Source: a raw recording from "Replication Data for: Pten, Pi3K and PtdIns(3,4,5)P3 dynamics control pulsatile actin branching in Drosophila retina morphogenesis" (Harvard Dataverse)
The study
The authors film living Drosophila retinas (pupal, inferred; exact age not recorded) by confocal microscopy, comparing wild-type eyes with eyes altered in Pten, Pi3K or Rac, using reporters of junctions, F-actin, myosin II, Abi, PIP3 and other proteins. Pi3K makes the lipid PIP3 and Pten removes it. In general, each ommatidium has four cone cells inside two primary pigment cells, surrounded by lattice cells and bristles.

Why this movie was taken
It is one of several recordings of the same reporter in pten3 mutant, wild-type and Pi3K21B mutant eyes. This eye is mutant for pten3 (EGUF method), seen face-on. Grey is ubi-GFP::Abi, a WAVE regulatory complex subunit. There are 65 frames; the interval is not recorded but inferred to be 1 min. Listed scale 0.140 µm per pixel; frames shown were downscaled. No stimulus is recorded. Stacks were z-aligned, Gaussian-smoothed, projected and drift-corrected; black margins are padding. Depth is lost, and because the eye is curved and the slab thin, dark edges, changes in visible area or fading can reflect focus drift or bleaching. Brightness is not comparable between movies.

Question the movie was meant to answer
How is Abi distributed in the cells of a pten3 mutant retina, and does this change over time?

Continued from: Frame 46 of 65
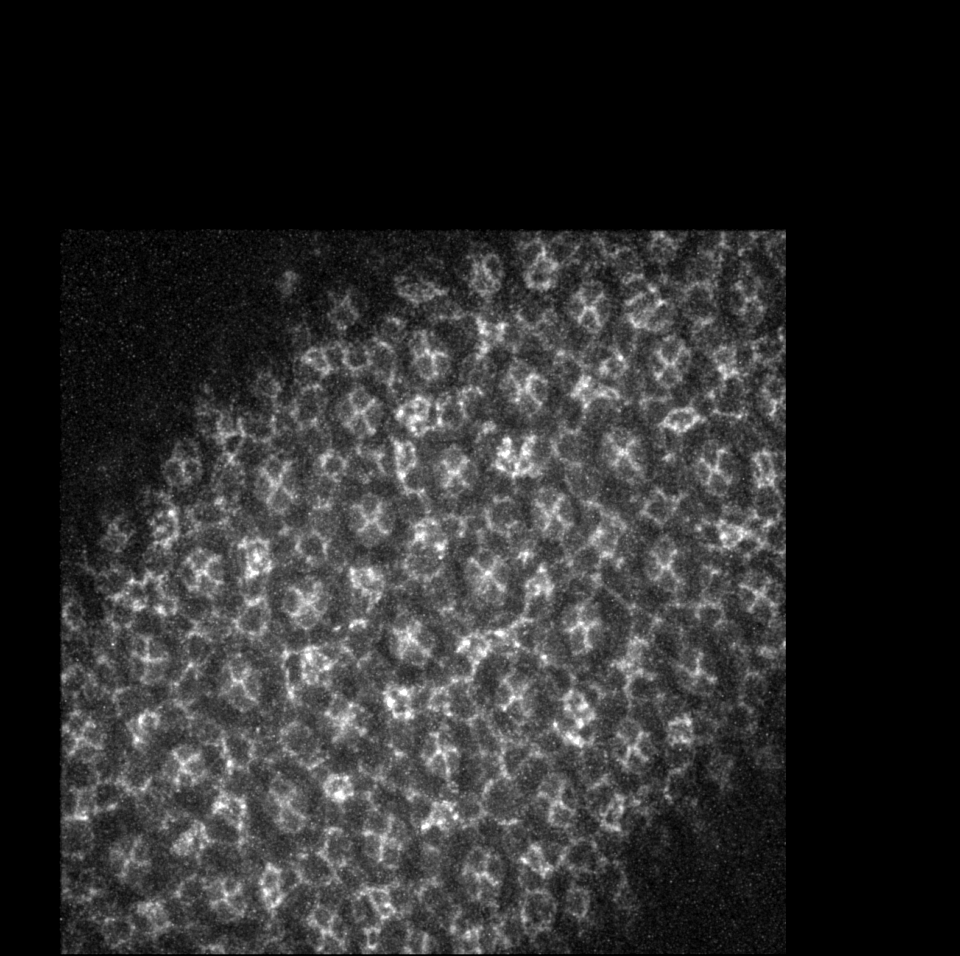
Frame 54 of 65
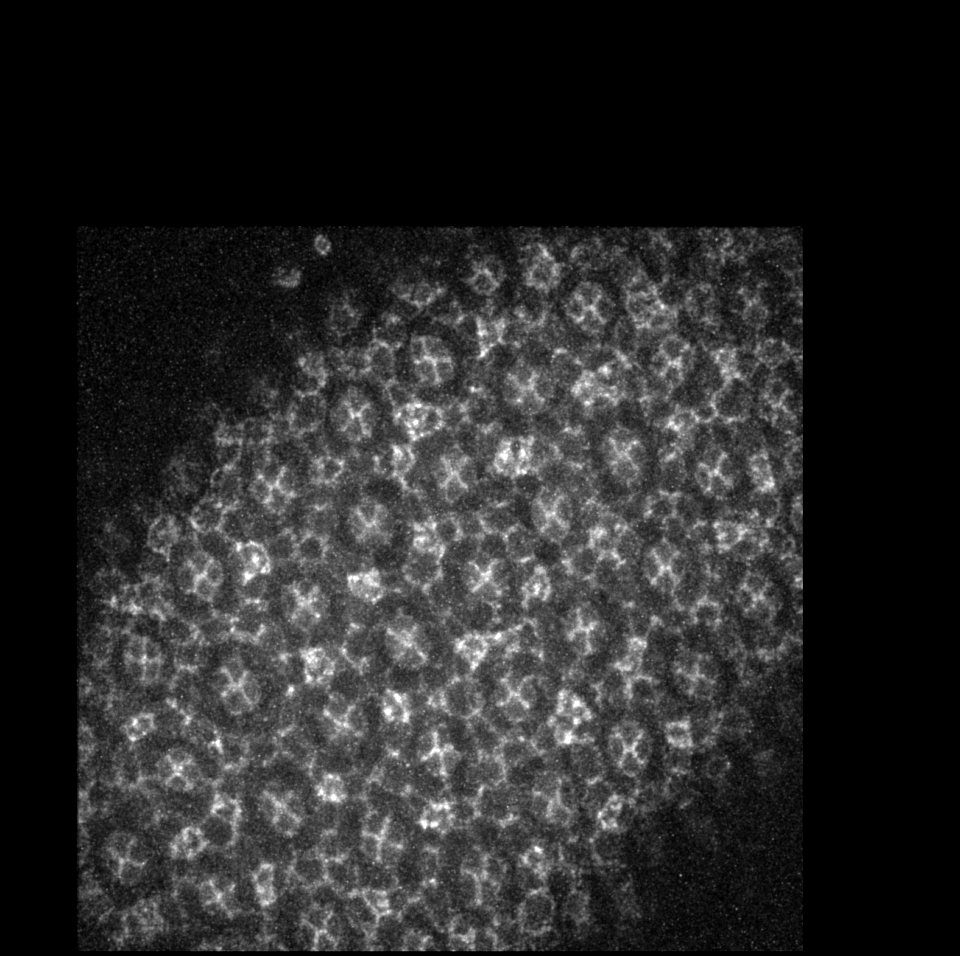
The mutant retina keeps its cell-level Abi bias for about eight more minutes (inferred interval), with rich clusters still beside the same cone cell quartets and no clear neighbour exchange. Abi is still being redrawn contact by contact. Beside one cluster, a long Abi-lined border loses most of its signal within about a minute, leaving a bright spot that lasts to the end. Near another quartet, a patchy arc tightens into a small closed ring and holds. Meanwhile, the lens-shaped outline breaks up late. The elongated outline beside another quartet softens but keeps its shape and its tail, and the drawn-out cluster near the centre of the eye stays extended, with its arm weaker in the final frame. Border patterns in this tissue therefore range from about a minute to more than twenty minutes in duration.

Because borders lose and gain Abi while neighbouring clusters stay rich, local WAVE complex exchange explains this better than bleaching. Branched actin assembly may move with it, but this reporter cannot show that. Several cone cell crosses sharpen as tissue along the curved edge fades, so depth shifts probably contribute.

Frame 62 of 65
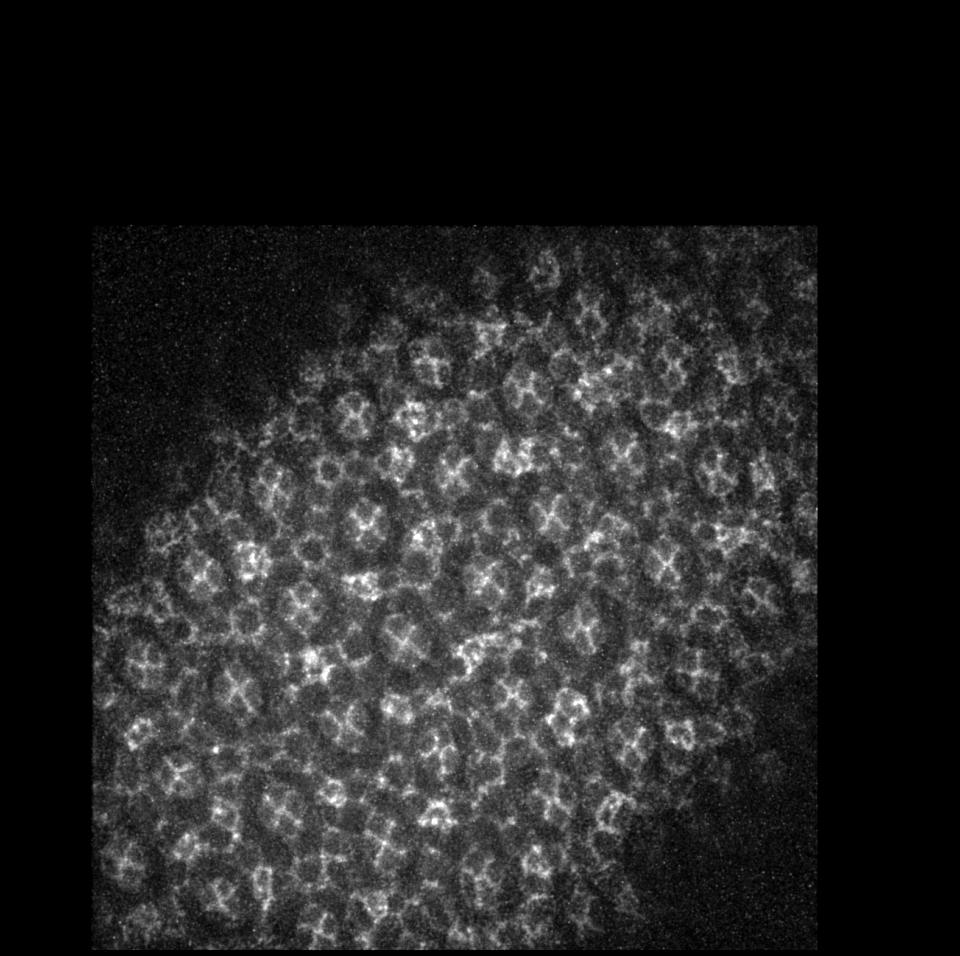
The mutant retina keeps its cell-level Abi bias for about eight more minutes (inferred interval), with the rich clusters still beside the same cone cell quartets and no clear neighbour exchange. Within clusters, Abi continues to shift between borders. The drawn-out cluster near the centre of the eye, triangular with a weaker arm at the start, again shows a beaded band along the adjoining border from about midway to the end. This is a renewed strengthening of the arm it has carried for over twenty minutes, with little net change in length, so that contact seems repeatedly favoured. Elsewhere, a patchy interommatidial cell ends with a closed ring, and a ring-like cluster collapses into a dimmer, compact patch.

These opposing changes fit local WAVE complex recruitment and release, probably redirecting branched actin assembly along particular contacts, although a stretched cell could underlie the lasting band. Along the curved edge, whole ommatidia fade together, cone cell crosses included, while some quartets farther in sharpen. That coordinated, position-dependent pattern points to the tissue surface leaving the slab, not Abi loss.

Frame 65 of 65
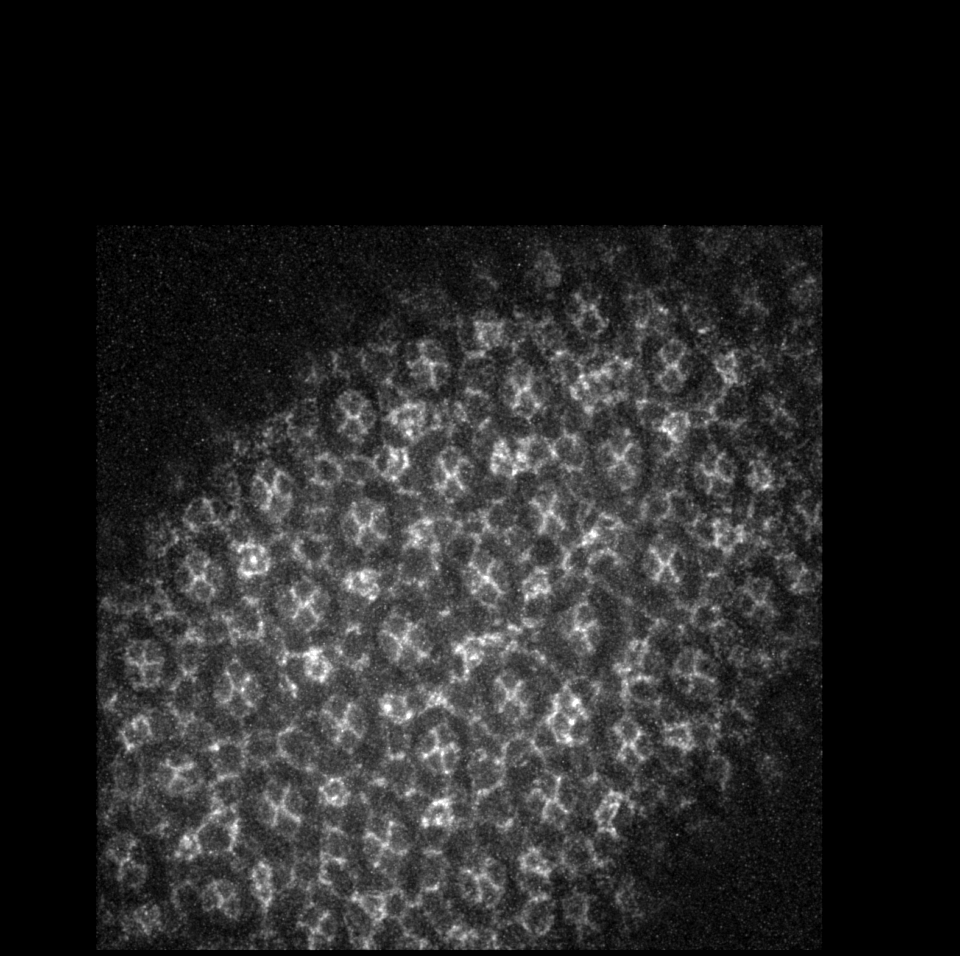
The mutant retina ends the recording with its cell-level Abi bias intact, while Abi is still shifting within rich clusters over these last three or so minutes (inferred interval). The beaded band near the centre of the eye persists, about half an hour after its arm first appeared, so that redistribution outlasts brief flicker. Near the curved edge, one cluster shows a sharper ring around its bright central spot within about a minute and holds it. The nested arrangement itself is not new: this cluster has had a central spot inside an Abi-lined frame since about frame 30. That durability would fit nested bristle-group cells, such as a socket cell around a shaft, though no marker identifies them. Another cluster's lobed outline gains a bright interior spot that is less distinct by the last frame, through local WAVE complex exchange or a depth change.

Cone cells keep Abi on their shared contacts; some crosses sharpen as edge ommatidia fade, again fitting focus drift.

Across the movie, then, Abi enrichment is stable by cell but changeable by contact. Whether Pten loss alters either feature needs the wild-type comparison.

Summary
Branched actin pushes cell contacts outward, opposing the actomyosin tension that shortens them. Abi marks where the WAVE complex, which can start branched actin assembly, is located, but not whether it is active. Over about 64 minutes (inferred interval), the pten3 mutant retina showed no clear neighbour exchange. Cone cells kept Abi on their shared contacts, primary pigment cells stayed Abi-poor, and selected sites between ommatidia, probably bristle groups, stayed rich.

Within that steady pattern, Abi was redrawn along individual borders over one to several minutes. An interommatidial outline re-formed at frames 9–12. A compact cluster near the centre extended a beaded arm at frames 33–35 and stayed elongated to the end, waxing and waning. A two-armed cluster showed two clear compartments at about frames 36–42, then granular walls. Local exchange of WAVE complex probably explains much of this, although cell shape or depth changes could contribute. Re-centring at frames 13 and 22 changed the sampled field, and at frame 42 the recorded depth shifted, restoring edge tissue while most cone cell crosses blurred. Edge fading is therefore mainly focus drift; near the centre the signal fell only about 10% over the whole movie.

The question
The movie answers partly. Abi is concentrated on cone cell contacts and in scattered interommatidial clusters, with weaker lattice outlines and little in primary pigment cells; frames 1, 13, 30, 46 and 65 all show this. It does change over time, but mainly within cells and along contacts: see frames 9–12, 30–46 and 46–54. Of 19 rich interommatidial sites followed from frame 22 to 65, 16 stayed richer than their surroundings throughout, while the arrangement of Abi within them lost most of its resemblance to its starting pattern over roughly half an hour.

It does not establish a rhythm, a change in total Abi, or accompanying contact expansion, because depth shifts, possible bleaching and the lack of a junction marker intervene. Two wild-type eyes in the same dataset show the same bias, with Abi on cone cells and bristle-like sites and little in primary pigment cells, so Pten loss does not create it. Bristle groups normally sit at every other corner of the lattice (PMC10690107). In those wild-type eyes the rich sites are compact and evenly placed; here, and in another pten3 eye, many look larger and irregularly placed. Ages and depths are not matched, so this is a lead rather than a result.

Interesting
First, primary pigment cells are Abi-poor beside Abi-rich cone cell contacts throughout, as in the wild-type eyes. They may rely less on WAVE complex at this depth. I am confident in the pattern, less so in the cause; full-depth stacks with a membrane marker and cell-specific Abi knockdown would test it.

Second, one interommatidial cell keeps a closed Abi ring for about half an hour. It becomes gapped from about frame 34, is about a quarter weaker at frame 46, and is broken through much of the last twelve minutes, while adjacent cone cell crosses keep their contrast. Whole-field fading explains this poorly, and the ring may be a long-lived but reversible cortical state. Confidence is moderate; Abi with F-actin and junction markers in full stacks would test whether actin and contact length follow.

Third, the compact cluster near the centre roughly doubles its length within a few minutes at frames 33–35, and its arm survives the depth shift at frame 42. It could be WAVE complex spreading along one border, or a bristle-group cell stretching. Confidence in the elongation is good, in its mechanism low; a bristle-lineage membrane marker and photobleaching of Abi would distinguish them.

